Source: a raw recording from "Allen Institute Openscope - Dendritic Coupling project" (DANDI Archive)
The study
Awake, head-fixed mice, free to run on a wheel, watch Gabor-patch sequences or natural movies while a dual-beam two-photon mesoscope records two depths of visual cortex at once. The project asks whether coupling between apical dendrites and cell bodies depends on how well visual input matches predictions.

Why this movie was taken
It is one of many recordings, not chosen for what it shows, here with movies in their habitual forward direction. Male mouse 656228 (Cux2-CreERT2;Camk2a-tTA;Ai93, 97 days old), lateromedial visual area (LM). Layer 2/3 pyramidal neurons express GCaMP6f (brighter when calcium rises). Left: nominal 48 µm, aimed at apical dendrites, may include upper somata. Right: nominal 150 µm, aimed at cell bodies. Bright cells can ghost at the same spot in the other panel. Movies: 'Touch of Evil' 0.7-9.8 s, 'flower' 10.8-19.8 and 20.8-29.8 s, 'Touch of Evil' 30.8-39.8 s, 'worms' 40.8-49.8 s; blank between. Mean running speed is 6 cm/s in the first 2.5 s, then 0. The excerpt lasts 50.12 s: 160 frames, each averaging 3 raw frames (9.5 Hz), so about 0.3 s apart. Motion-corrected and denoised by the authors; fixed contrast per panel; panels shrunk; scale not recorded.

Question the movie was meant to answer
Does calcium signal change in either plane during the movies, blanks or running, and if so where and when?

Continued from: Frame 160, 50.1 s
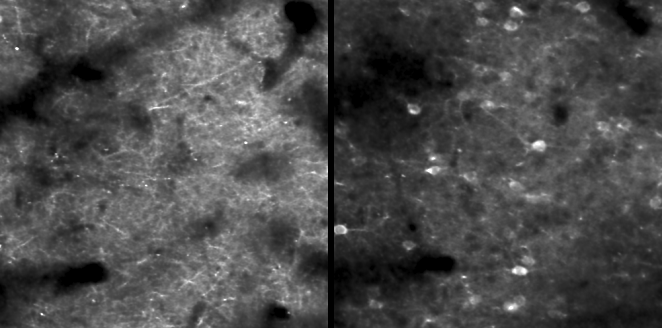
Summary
Layer 2/3 pyramidal neurons integrate input at their cell bodies and, through apical tufts near the surface, receive feedback and long-range input. Spikes or local dendritic events admit calcium, and GCaMP6f reports it before clearance.

Here area LM was sparsely active: most deep somata held steady for 50 s. Its clearest behaviour was a staggered sequence played three times, from 3.5, 23.3 and 33.4 s. A shallow dendritic group fired with a deep process and a hazy deep soma, then an upper soma, a lower soma, a short process and the lower soma again, over about 3 s. Other shallow groups flared for about a second or less (17.7, 19.5, 29.6, 39.1, 49.2 s), and a few other somata fired alone (13.6-14.5, 27.4-27.7, 39.7, 47.9 s). The strongest event, at 10.7 s, filled one deep soma and its dendrites while separate shallow segments brightened. An axon-like row of beads fired at 30.6, 39.4 and 47.0 s, and partly again near 49 s. Joint activity suggests coupling or shared input, but no soma was traced to a tuft.

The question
Yes, in both planes, during movies and around blanks, but only in scattered cells and processes; no clip evokes a broad onset response. The sequence runs about 2.6 to 5.7 s after onset in both Touch of Evil showings and in the clip from 20.8 s, each step within about 0.3 s, while amplitudes vary. It is absent from the first flower clip and from worms. Repeats this exact are unlikely to be chance and favour stimulus locking; mouse visual cortex shows movie responses of fixed timing and variable size in other work (PMC8397750). But the clip from 20.8 s is listed as flower, so the sequence does not follow the titles. Either that title is wrong or an ensemble is replayed at fixed times after some onsets. The events around 10.7 and 30.6 s fall in or beside blanks. Running cannot be judged: it averaged 6 cm/s only in the first 2.5 s, overlapping the first clip's onset, when some shallow dendrites were already dimming.

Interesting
First, the sequence joins both depths only at its first step and keeps its order across three showings. Confidence that it recurs is high; in its cause, low to moderate, because titles and responses disagree. A photodiode record or saved stimulus frames, with many shuffled repeats, would decide between scene content and time since onset.

Second, several shallow groups recur late in clips: the pair beside the upper vessel at 8.7 and 8.8 s (19.5 and 29.6 s), and the group near the lower vessels at 8.3 and 8.4 s (39.1 and 49.2 s) in clips of different titles. The pair was also bright at the start. Confidence that the same branches fire is high; in late tuning or anticipation of clip end, low. Varying clip length would test this.

Third, the recurring beads may be boutons of a layer 2/3 axon, their slow decline after 47.0 s reflecting continued firing or calcium retention. Confidence that one set recurs is high, in boutons moderate; spines or crossing dendrites could look similar. A presynaptic GCaMP or synaptophysin label, with faster imaging, would decide.

Fourth, many shallow flares had no distinct deep partner, and several somatic bursts no shallow one. This could mean local dendritic spikes and weak back-propagation, or unsampled partners and small bursts below detection; in population imaging of such mice, most events of one or two spikes are missed (PMC8060029). One shallow segment directly above a firing soma at 27.4 s may be its apical dendrite, though a ghost is possible. Confidence in decoupling is low. Sparse labelling with simultaneous imaging of identified soma and tuft would separate these.

